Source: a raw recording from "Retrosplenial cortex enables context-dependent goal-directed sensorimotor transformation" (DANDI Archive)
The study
Thirsty head-fixed mice learn to lick for water within 1 s of a 3 ms deflection of one whisker, but only while one of two background noises plays (alternating every 20 trials); licking after a 10 ms tone is always rewarded. The authors ask how context changes the flow of cortical activity from sensation to movement.

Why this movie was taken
It is one excerpt from many imaging sessions, not chosen for what it shows. Awake female mouse RD054, left dorsal cortex through cleared skull, GCaMP6f in layer 2/3 excitatory neurons (line inferred). Brighter means more population calcium, but blood volume also alters brightness; single cells are not resolved. One dF/F panel: each pixel minus its own 25th percentile in the clip, black -1.3%, white +3.8%, no haemodynamic, motion or bleaching correction. Anterior right, lateral up, midline along the bottom; the top right corner is outside the brain. 200 frames, 0-29.85 s, each averaging 15 raw frames (100 Hz), so about 0.15 s apart. Approximate atlas positions (x from left, y from top, %): whisker S1 (36,42), whisker S2 (34,26), whisker M1/M2 (70,81), retrosplenial (43,90). Pink noise (whisker unrewarded): whisker deflections at 2.9 and 23.0 s, no-stimulus trial at 14.0 s, no lick response in any; other movements are not listed.

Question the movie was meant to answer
Does the cortical signal change around whisker deflections in the unrewarded context, where and when, and how does this compare with the no-stimulus trial and the periods between trials?

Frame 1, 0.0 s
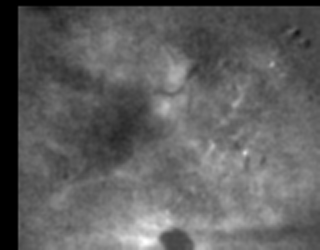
The dorsal cortex of this awake mouse is a sheet of connected sensory, motor and association areas, seen here through layer 2/3 excitatory neurons whose GCaMP6f brightens when spiking lets calcium in. In rodents, a whisker deflection normally reaches whisker S1 through brainstem and thalamus within about 10 ms, then engages S2 and whisker motor cortex, and downstream frontal circuits can turn it into licking. Here pink noise tells the mouse that whisker deflections earn nothing, so the experiment probes how far that sensory signal travels when no lick follows.

Nearly three seconds before the first deflection, the cortex is already unevenly active. Retrosplenial cortex near the midline is high relative to its own low level in the clip, and two smaller patches anterior to whisker S1, split by a vessel, are also raised; these probably lie in face or limb somatosensory cortex. Whisker S1 borders a broad low zone extending posteriorly and medially, near or below its 25th percentile, while S2 and whisker motor cortex are intermediate. This pattern probably reflects ongoing internal state or unlisted movement, though blood volume could contribute, especially along vessels and the midline. One frame cannot show whether any area is rising or falling.

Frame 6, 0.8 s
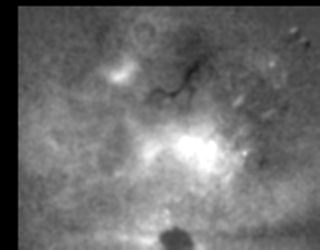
Limb somatosensory cortex and adjoining motor cortex probably switch on together here, about two seconds before any whisker deflection, so this is spontaneous or movement-related activity. Between 0.5 and 0.6 s, a broad territory anteromedial to whisker S1 brightens, then by 0.8 s its signal concentrates in an intense anterior core with a weaker posterior lobe. A small focus beside whisker S2 rises in the same step; S2 carries its own body map, so both may be receiving the same input. A limb or postural movement, with its sensory feedback, is the likeliest cause, but movements are not listed.

A jump within one 0.15 s sample favours calcium over slower blood-volume change. Before it, the patches anterior to whisker S1 fade; given the limb territory's more medial position, they were more likely face than limb cortex. Whisker S1 recovers to intermediate without a focal peak, while the retrosplenial signal weakens.

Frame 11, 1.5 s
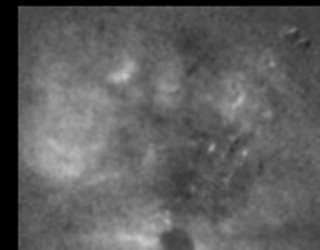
The limb sensorimotor burst ends while posterior cortex, probably visual areas, stays active, still over a second before any whisker deflection. The limb core loses most of its signal between 0.8 and 1.1 s, about as fast as GCaMP6f allows after a brief burst. By 1.5 s this territory and the cortex medial to it, toward whisker motor cortex, are low; neurons may be quieter, but a delayed rise in blood volume after the burst would also darken them.

Posterior cortex does not take over from limb cortex: it starts to climb in the same sample as the limb burst, at 0.6 s, then outlasts it, peaking at 1.2-1.4 s before weakening. A shared onset with different durations fits one movement or arousal change reaching both; spontaneous movements accompany brain-wide activity, including visual cortex, in mice (PMC10620084). The focus by whisker S2 dims by 1.2 s, then returns at 1.4 s while limb cortex keeps falling, so shared input cannot explain all its activity. Patches anterior to whisker S1, including one in anterolateral cortex, rise modestly, perhaps with facial movement. Whisker S1 shows no focal peak.

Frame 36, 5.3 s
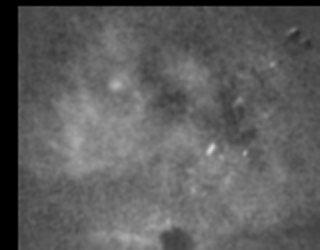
The 2.9 s whisker deflection is followed at once by activity in whisker cortex, then by a broader sensorimotor rise and a deep dip. By 3.0 s a small focus brightens at whisker S1's anterior edge, probably the deflected whisker's part of barrel cortex. By 3.2 s this site reaches 2.6%, from 0.9% just before; whisker S1 and S2 rise with it and a band spreads anteromedially into limb cortex. Whisker motor and adjoining frontal cortex rise more weakly, from 0.3 to 1.3%. Most of this decays by 3.5 s. A focus first and a wider rise second fits a whisker response; C2 deflection evokes focal S1 and S2 signals (PMC8285666). But whisker S1 was already climbing from 2.6 s, and the wide phase could include movement.

From 3.8 s lows open at whisker S1's posterior edge and in probable face and limb cortex, merging into a deep dip by 4.1 s that clears by 5.3 s. Vessel dilation commonly darkens GCaMP images, but this low does not map onto the tissue just active, so it is not simply the response's vascular echo. It also comes far later than the rapid orofacial suppression known from successful trials in trained mice (PMC8285666).

Ongoing activity complicates attribution: at 2.1 s posterior, probable face and frontal motor areas were raised together, fading before the deflection.

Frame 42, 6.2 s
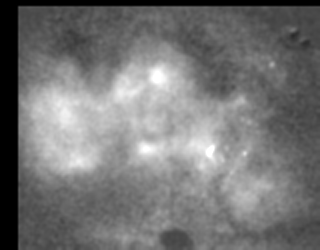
Spontaneous activity recruits the cortex region by region, then bursts across sensorimotor areas, over three seconds after the deflection and with no listed stimulus. Probable face cortex flashes first, at 5.4 s, and fades. Posterior cortex strengthens through 5.8 s and by then includes whisker S1, at 2.2%, so it is not purely visual; arousal or movement remains likely. A medial patch peaks at 5.6-5.7 s, closer to probable hindlimb than to whisker motor cortex, and neighbouring limb sensorimotor cortex rises by 6.0 s while lateral frontal cortex darkens.

Between 6.0 and 6.2 s, probable face cortex, whisker S1 and its S2 border, limb cortex and whisker motor cortex all brighten within one sample; face cortex gains about 3%, too focal and fast for blood volume alone. Whisking as part of a face or body movement would explain this joint activation, but movements are not listed. Their order within 0.15 s is unresolved. Whisker S1 reaches 2.6%, above its 1.8% after the 2.9 s deflection, and whisker motor cortex 1.4%. Activation of either area between unrewarded trials therefore cannot by itself identify a whisker-evoked response.

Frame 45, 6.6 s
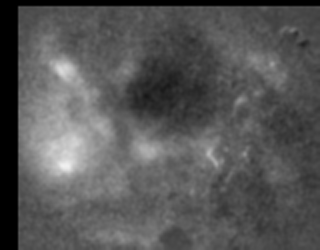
The sensorimotor burst collapses region by region, while posterior cortex stays active. Whisker motor cortex and probable face cortex lose about half their signal by 6.3 s and most of it by 6.5 s. Whisker S1 is still at 1.9% at 6.3 s, with a small focus at its S2 border, and fades by 6.6 s. Probable limb cortex holds through 6.5 s and then drops. Such staggered endings suggest that each area follows its own input, perhaps different phases of one movement, rather than a single shared pulse.

Cortex anterior to whisker S1 then falls below baseline, with whisker S1 at the edge. Calcium decay explains the loss of the bright signal; the undershoot probably adds vessel dilation, perhaps partly driven by the face-cortex flash 1.2 s earlier, though neuronal suppression remains possible. Its resemblance to the 4.1 s dip, without a recent deflection, shows that such dips are not whisker-specific.

Posterior activity splits into a medial, probably visual, focus and a lateral one that strengthens, perhaps in lateral visual or auditory cortex.

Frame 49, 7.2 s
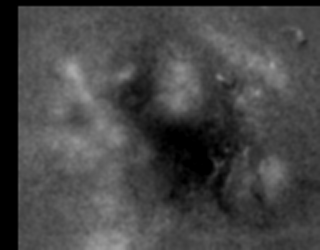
The low signal now moves from face cortex into limb sensorimotor cortex, in the same order in which these areas were last active. The dip is centred anterior to whisker S1 until 6.9 s, then deepens medially through probable limb cortex, which stayed bright until 6.5 s. This sequence strengthens the case for delayed vessel dilation after local activity, although inhibition following the burst could follow the same order.

Inside the dip, probable face cortex reactivates between 6.9 and 7.0 s and grows by 7.2 s. Such a fast, confined rise favours calcium over blood volume. A frontal patch, anterior and lateral to whisker motor cortex, rises alongside it; both may serve a renewed face movement, but none is listed. Whisker S1 stays low, with only a small focus returning near its S2 border.

Posterior activity meanwhile wanes: the probable visual focus collapses after 6.8 s, while cortex posterior to the retrosplenial reference site, near the midline, strengthens.

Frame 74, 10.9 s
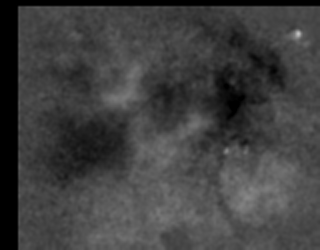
Two more unlisted sensorimotor events run their course beside a long medial frontal low. By 7.8 s, a strong band spans probable face and limb cortex and reaches lateral frontal cortex, overlapping tissue that was near or inside the dip at 7.2 s, so that dip did not mean lasting silence. A face or forelimb movement is the likeliest cause. The band is gone by 8.4 s.

At 8.7-8.9 s whisker areas activate with no deflection: a compact focus at whisker S2 reaches 2.6%, whisker S1 1.5%, with a lateral posterior focus. Whisking or other facial movement is likely. Lateral frontal cortex brightens with them as a sharp strip along the brain's edge, where motion may contribute.

Medial frontal cortex, including whisker motor cortex, stays below baseline throughout this, recovering only around 10 s. It was already low before the band appeared, so the band did not cause the low. Vessel-shaped lines within it implicate blood volume.

At 10.4 s, whisker S1 and neighbouring cortex rise again, perhaps with self-generated whisking. By 10.9 s only a strip near whisker S1 persists, posterior and lateral frontal cortex are low, and whisker motor cortex is slightly raised. That order resembles sensory-to-motor flow, but recovery from the earlier low could also produce it.

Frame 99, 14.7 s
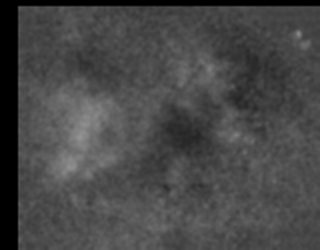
The no-stimulus trial at 14.0 s starts on top of a sensorimotor event already under way, so it is not a quiet baseline. By 11.6 s, posterior and whisker somatosensory cortex rise together, perhaps with arousal, though blood volume could contribute to so broad a change. At 12.2 s, activity resolves into separate foci: two lateral ones posterior to whisker S1 and S2, probably in auditory or lateral visual cortex, and one in probable face cortex. Whisker motor cortex is low. Within one sample, at 12.3 s, these foci give way to a brief flash in tongue/jaw motor and probable limb cortex, so facial or licking-related movement outside the trials is possible. All are gone by 12.9 s.

From 13.1 s, probable face and limb cortex activate, peaking near 13.4 s and reaching whisker S1's anterior edge, and remain active at 14.1 s; movement is the likeliest cause. No new focus appears at that edge after 14.0 s. By 14.7 s limb cortex is slightly below baseline, perhaps through vessel dilation, while posterior, probably visual, cortex strengthens gently. Dips and posterior rises after trial onset therefore need not be whisker-evoked.

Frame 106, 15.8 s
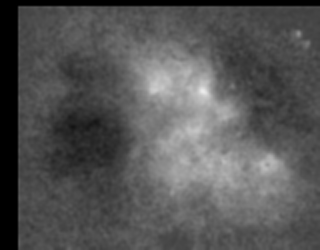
In the no-stimulus trial, posterior and whisker cortex burst and hand over to sensorimotor cortex, with no deflection or lick response. The modest posterior signal persists through 15.0 s, then surges by 15.3 s and peaks at 15.5 s as a ring, strongest laterally. The ring's anterior rim includes whisker S1, at 2.4%, more than the 1.8% there after the 2.9 s deflection, so barrel cortex takes part without a whisker stimulus. Its weaker centre lies between whisker S1 and the expected middle of V1, probably near the border where rostrolateral cortex receives both visual and whisker inputs (PMC12436497); the ring therefore cannot simply be read as higher visual areas around V1. Arousal, an eye movement, whisking or spontaneous activity could drive it.

By 15.6 s the ring has largely collapsed, near the limit of GCaMP6f decay, while probable face cortex, active since 15.0 s, strengthens. By 15.8 s, limb and medial frontal cortex, including whisker motor cortex, join within one sample, again suggesting movement. The order alone does not show that posterior cortex drives them.

Posterior cortex now falls below baseline, deepest in the ring's centre and medial part rather than its brightest lateral band. Suppression may therefore contribute alongside vessel dilation, although residual calcium could mask the lateral dip.

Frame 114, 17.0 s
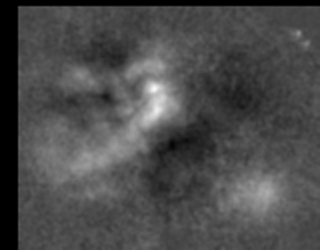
Sensorimotor activity keeps changing region two to three seconds after no-stimulus onset. At 15.9 s, whisker S1 and its S2 border flare, whisker S1 reaching 2.7%, its highest so far and well above its level after the deflection. Posterior cortex briefly rebrightens around a less active centre. So quick a reversal shows that the 15.8 s posterior dip was not lasting silence; brief suppression is possible, but new calcium could equally mask vessel dilation.

By 16.2 s, limb sensorimotor cortex dominates while probable face cortex falls low; by 16.5 s, the strongest signal lies in medial frontal cortex, near or just anterior to whisker motor cortex, which has been raised since 15.8 s. A movement with successive motor and sensory phases could explain this.

By 17.0 s, tissue just anterior to whisker S1 goes from low to intensely active within about 0.2 s, gaining over 3%, which favours calcium, probably in anterior barrel or neighbouring face cortex. A weaker band continues into posterior cortex, and the frontal patch, faded at 16.8 s, strengthens again. Combined sensory and frontal activation therefore needs no deflection. Limb cortex is now low, again consistent with delayed dilation or inhibition.

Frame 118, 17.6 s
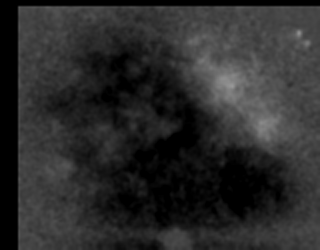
Much of the sensorimotor and medial cortex now falls from activity into a deep shared low, while lateral frontal cortex becomes active. Tissue anterior to whisker S1 stays intense at 17.1 s. By 17.2 s its signal weakens and spreads forward as the posterior band fades, and limb cortex partly recovers from its low. Whisker motor cortex, raised until 17.1 s, is low by 17.4 s and among the deepest areas by 17.6 s.

The low deepens and widens sharply over 0.3 s, engulfing limb cortex and whisker S1. GFP-labelled cortex, which has no calcium signal, can darken as fast and as deeply during behaviour, so speed alone does not show that neurons fell silent; reduced firing with GCaMP6f decay, vessel dilation and motion could all contribute. The opposite rise in lateral frontal cortex, low at 17.0 s, argues against a uniform brightness loss. This strip probably includes orofacial motor cortex, so mouth or face movement is possible. No deflection occurred in the preceding 14 s, and this is the broadest dip so far.

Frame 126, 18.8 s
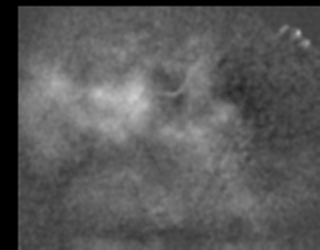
Whisker S1 climbs out of a deep low into strong activity, with no deflection due for another four seconds. The shared low first contracts onto whisker S1 and cortex just anterior to it, deepest at 18.1-18.3 s. That is about 1.2 s after the intense activity there, supporting delayed vessel dilation, although reduced firing may still contribute.

Other areas switch separately. Lateral frontal cortex fades by 18.0 s, a patch lateral to whisker motor cortex flashes at 18.1 s, and a focus posterior to whisker S1 strengthens by 18.3 s. By 18.6 s that focus is gone and anterolateral, probably face, cortex flares as the low fills in.

By 18.8 s, activity spans whisker S1, its S2 border and lateral posterior cortex. This sudden rise favours calcium, perhaps from self-generated whisking or arousal, but a newly sharp vessel outline suggests blood-volume change or brain motion also contributes. Whisker motor cortex recovers to only modest levels, so whisker S1 can activate strongly without a comparable motor peak.

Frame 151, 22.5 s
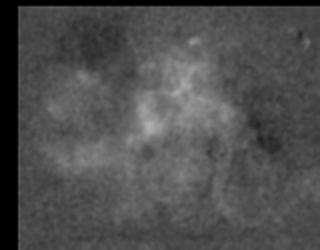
Posterior cortex and whisker S1 crash from activity into a deep low by 19.4 s and largely recover by 20.0 s, so the strong whisker S1 signal at 18.8 s was brief. The low is deepest posteromedial to the most active tissue, probably in visual cortex. Reduced firing and vessel dilation may both contribute; its speed does not separate them.

Frontal motor cortex brightens by 20.0 s, and at 20.1 s almost the whole cortex activates within one sample: posterior and whisker S1, limb, face, whisker motor and frontal areas together, with no deflection. By 20.3 s the strongest signal lies in limb and anterolateral motor cortex. A whole-body or orofacial movement is likely; so wide a rise may also carry some blood-volume or motion signal. A second phase by 20.7 s runs from posterior cortex past whisker S1's anterior edge toward whisker motor cortex, while probable face cortex, active at 20.1-20.3 s, is now low. Lateral frontal cortex follows at 20.9-21.0 s. By 21.3 s this shrinks to limb sensorimotor cortex and a focus beside whisker S1. Face cortex is active again by 21.9 s.

At 22.5 s that face activity persists, broader but weaker, while whisker S1 and whisker motor cortex are intermediate. The 23.0 s deflection will probably arrive on an uneven, recently active cortex.

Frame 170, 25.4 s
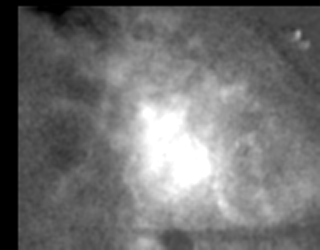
The second whisker deflection, at 23.0 s, is followed within about a sample by a compact focus in whisker cortex, then more than two seconds later by a massive limb-centred sensorimotor burst. Just before the deflection, posterior foci and probable face cortex are active and whisker S1's anterior edge is quiet, near 0.4%. At 23.1 s a focus appears there and jumps to 1.4%, within about 0.1 mm of the 3.0 s focus; it peaks near 1.5% at 23.3 s and opens into a ring by 23.4 s. The coincidence of place and timing fits an evoked barrel-cortex response. It is smaller than the first, and whisker motor cortex stays flat near 0.8%, so this time the signal hardly spreads forward.

The deep dip seen 1.2 s after the first deflection does not recur; the same barrel site strengthens instead at 24.3 s, further evidence that the dip was not a fixed whisker response and that this site is not active only after deflections. The focus widens by 24.9 s, then by 25.4 s activity saturates through probable limb cortex, with a weaker rise across frontal cortex. So late a burst suggests body movement rather than direct whisker input; sharp contrast at vessels and the midline suggests brain motion or blood volume also contributes.

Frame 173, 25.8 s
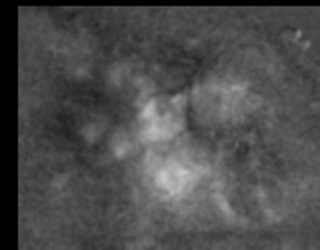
The limb-centred burst shuts off within about 0.4 s, and its loss uncovers two separate sensorimotor territories. By 25.5 s a cleft divides the core: one part lies just anterior to whisker S1, probably in face or forelimb cortex, and the other lies more medially, probably in hindlimb or trunk cortex. Both dim through 25.6 s and remain moderately raised at 25.8 s. Firing probably stopped or fell sharply and GCaMP6f then decayed, although clipping at the peak hides the true rate. Joint activation of two body territories fits a whole-body or postural movement.

Lateral frontal cortex fades less, leaving a patch that may reflect continuing motor drive, while anterolateral cortex and tissue posterior to whisker S1 fall low. Small foci stand out posteromedial to whisker S1, but whisker motor cortex forms no distinct peak. The midline vessel and posterolateral edge lose their strong contrast as the burst ends, supporting a transient brain-motion contribution to its apparent size.

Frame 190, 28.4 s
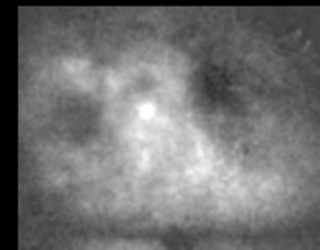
A new round of sensorimotor activity follows the shutdown, reaching whisker areas more than four seconds after the deflection. By 26.3 s little but tissue just anterior to whisker S1 stays raised, and at 26.7 s a deep low fills the former burst territory. That is about 1.3 s after the 25.4 s peak, consistent with delayed vessel dilation, reduced firing or both.

Tongue/jaw somatosensory cortex then lights up from 27.0 s and peaks intensely at 27.3 s, while posterior cortex darkens; orofacial movement is likely. The same tissue falls deeply low by 27.9 s. At 27.4 s the whisker S1-S2 border and whisker motor cortex are raised together, whisker motor cortex to 2.4%, which suggests self-generated whisking. Medial cortex, probably trunk or hindlimb, dominates from 27.9 s.

By 28.4 s activity extends from somatosensory to whisker motor cortex. A compact, saturated focus stands at whisker S1's anteromedial edge, raised briefly to 2.3% at 27.4 s and almost exactly where the focus appeared after the 23.0 s deflection. The same barrel group can evidently activate strongly with no listed stimulus, perhaps through self-generated touch or whisking. The dark midline suggests that blood volume or brain motion also contributes.

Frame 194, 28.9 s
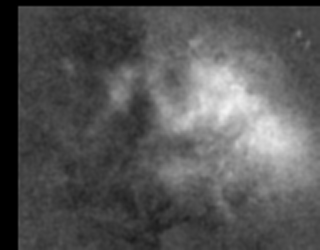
The sensorimotor burst reaches its greatest strength and then moves its peak from somatosensory and limb into lateral frontal cortex within half a second. By 28.5 s, saturated activity joins the focus beside whisker S1 to probable limb cortex, with a tail near whisker motor cortex, at 2.6%. That focus was one of several active sites, not a proven source: medial limb cortex had been strong since 28.1 s, and whisker motor cortex was already raised at 28.4 s. By 28.7 s the burst contracts to limb cortex, by 28.8 s it is weaker and extends farther forward, and by 28.9 s the strongest signal lies in lateral and anterior frontal cortex.

Lateral frontal cortex was the deepest low at 28.4 s, so its quick, local reversal favours new calcium over blood volume. Successive movement phases, ending with orofacial drive, could explain the sequence, as could a spontaneous travelling wave; licking outside the response windows is not listed. Limb cortex has largely dimmed and whisker S1 is only moderately raised, strongest near its S2 border. The dark midline fades with the burst, again suggesting a transient motion or blood-volume contribution.

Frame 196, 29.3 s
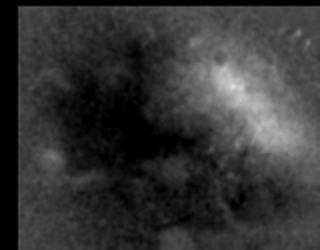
The sensorimotor burst ends from back to front: somatosensory cortex drops into a deep low while lateral frontal cortex keeps its activity longest. By 29.1 s the signal has withdrawn from limb cortex into a frontal strip, which narrows and dims by 29.3 s but stays in place. That persistence favours continuing local drive, perhaps for orofacial movement, over a wave simply travelling on, though no movement is listed.

The low spans whisker S1, its posteromedial neighbours and limb cortex, and the S1-S2 focus disappears. It arrives about 0.8 s after the intense activity beside whisker S1 and falls mostly on tissue that had just been active, as calcium decay followed by vessel dilation would predict. Reduced firing may add to it, but cortex without a calcium indicator can darken this fast, so speed does not prove it. A small posterior focus, probably visual, appears at 29.1 s and is still present at 29.3 s, so the silence is not global. Whisker motor cortex is also low. Six seconds after the deflection, these changes look spontaneous or movement-related rather than whisker-evoked.

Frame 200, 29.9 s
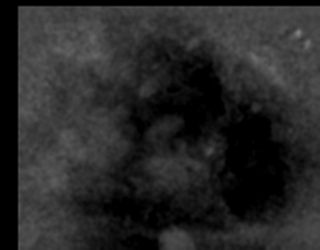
Frontal cortex switches off almost at once and sinks into a deep low while somatosensory cortex recovers only partly, so the low passes from back to front, as the activity did. The lateral frontal strip vanishes by 29.4 s, near the limit of GCaMP6f decay, so its drive probably stopped abruptly. Limb cortex rebounds moderately by 29.6 s, then weakens; whisker S1 climbs back almost to baseline by 29.6 s but is low again at 29.7-29.9 s. By the end the low covers tongue/jaw S1 and M1, anterolateral motor and whisker motor cortex, nearly a third of the cortex. It falls mainly on tissue active about 1 s earlier, fitting delayed vessel dilation, though reduced firing cannot be excluded.

Across the clip, both deflections were followed within about 0.3 s by a focus at the same anterior edge of whisker S1, reaching 2.6 and 1.5%, while the no-stimulus trial showed none. Whisker motor cortex rose after the first only. Larger events, several including whisker S1 and whisker motor cortex, occurred between trials and in the no-stimulus trial. Two unrewarded deflections therefore suggest a small barrel-cortex response but cannot measure it or show how reliably it spreads forward.

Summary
The dorsal cortex of this awake mouse works as linked sensory and motor areas that are active even without a task stimulus. Short regional bursts, probably tied to movement and arousal, alternate with lows that may mix reduced firing with blood-volume change. Probable limb cortex bursts at 0.6-0.8 s, together with a longer posterior rise. The 2.9 s deflection is followed by a focus at whisker S1's anterior edge at 3.0 s, a wider somatosensory and weaker frontal rise at 3.2 s, and a dip at 4.1 s. Between trials, face, limb, whisker S1 and whisker motor areas brighten together at 6.2 s, and whisker S1 and S2 at 8.7 s. In the no-stimulus trial (14.0 s), a ring that includes whisker S1 peaks at 15.5 s, whisker S1 flares at 15.9 s, and tissue just anterior to it at 17.0 s. Whisker S1 is strong again at 18.8 s, and nearly the whole cortex activates at 20.1 s. The 23.0 s deflection is followed by a compact focus at the first site at 23.1 s, then a saturated limb-centred burst at 25.4 s. A final burst shifts from somatosensory to lateral frontal cortex (28.4-28.9 s), and a deep frontal low ends the clip.

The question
The movie answers this partly. After both deflections a focus appears at whisker S1's anterior edge, at the same place to about 0.1 mm, within roughly 0.1-0.3 s: 0.9 to 2.6% at the first, 0.4 to 1.5% at the second. Local rises this focal occur there in only about 3% of the clip's samples, and none follows the no-stimulus onset. After the first, S2, limb and medial frontal cortex rise too, whisker motor cortex from 0.3 to 1.3%; after the second, whisker motor cortex stays flat. Another unrewarded deflection in this mouse shows the same order, a weak barrel focus then a wider frontal and limb rise, and a GFP mouse shows no such focus. A small sensory response with variable forward spread is therefore likely. Its size is uncertain: whisker S1 was already climbing before the first, and the wider rise may include movement. The 4.1 s dip did not recur. Whisker S1 reached larger values without deflection (6.2, 15.5, 15.9, 18.8 s), as did whisker motor cortex (16.5, 27.4 s), so amplitude alone cannot identify a whisker response. Without rewarded trials from this clip, context cannot be judged.

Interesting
1. The site active after both deflections also lights up alone, at 24.3 s and, saturated, at 28.4 s. The same barrel group may be driven by self-generated whisking or touch. Confidence in the shared place is good, in the cause low. Whisker video and a mapped single-whisker response would test it.

2. Some lows fall on tissue active about a second earlier (18.1, 29.3, 29.9 s), but the 4.1 s low does not, and averaged over the clip the undershoot after a burst is weak. The GFP mouse darkens as fast and as deeply, so speed cannot show that neurons fell silent. Confidence that blood volume or motion contributes is moderate. Interleaved calcium-independent excitation with electrophysiology would separate the causes.

3. The 15.5 s ring spans posterior cortex and whisker S1 around a weaker centre, perhaps near rostrolateral cortex, which receives visual and whisker inputs (PMC12436497). It could mark combined whisking and gaze or arousal. Confidence is low: one event, no area map. Pupil and whisker video with retinotopic mapping would test it. Lateral frontal cortex staying active as somatosensory cortex falls (17.6, 29.3 s) is clear in those events but is not a rule across the clip.

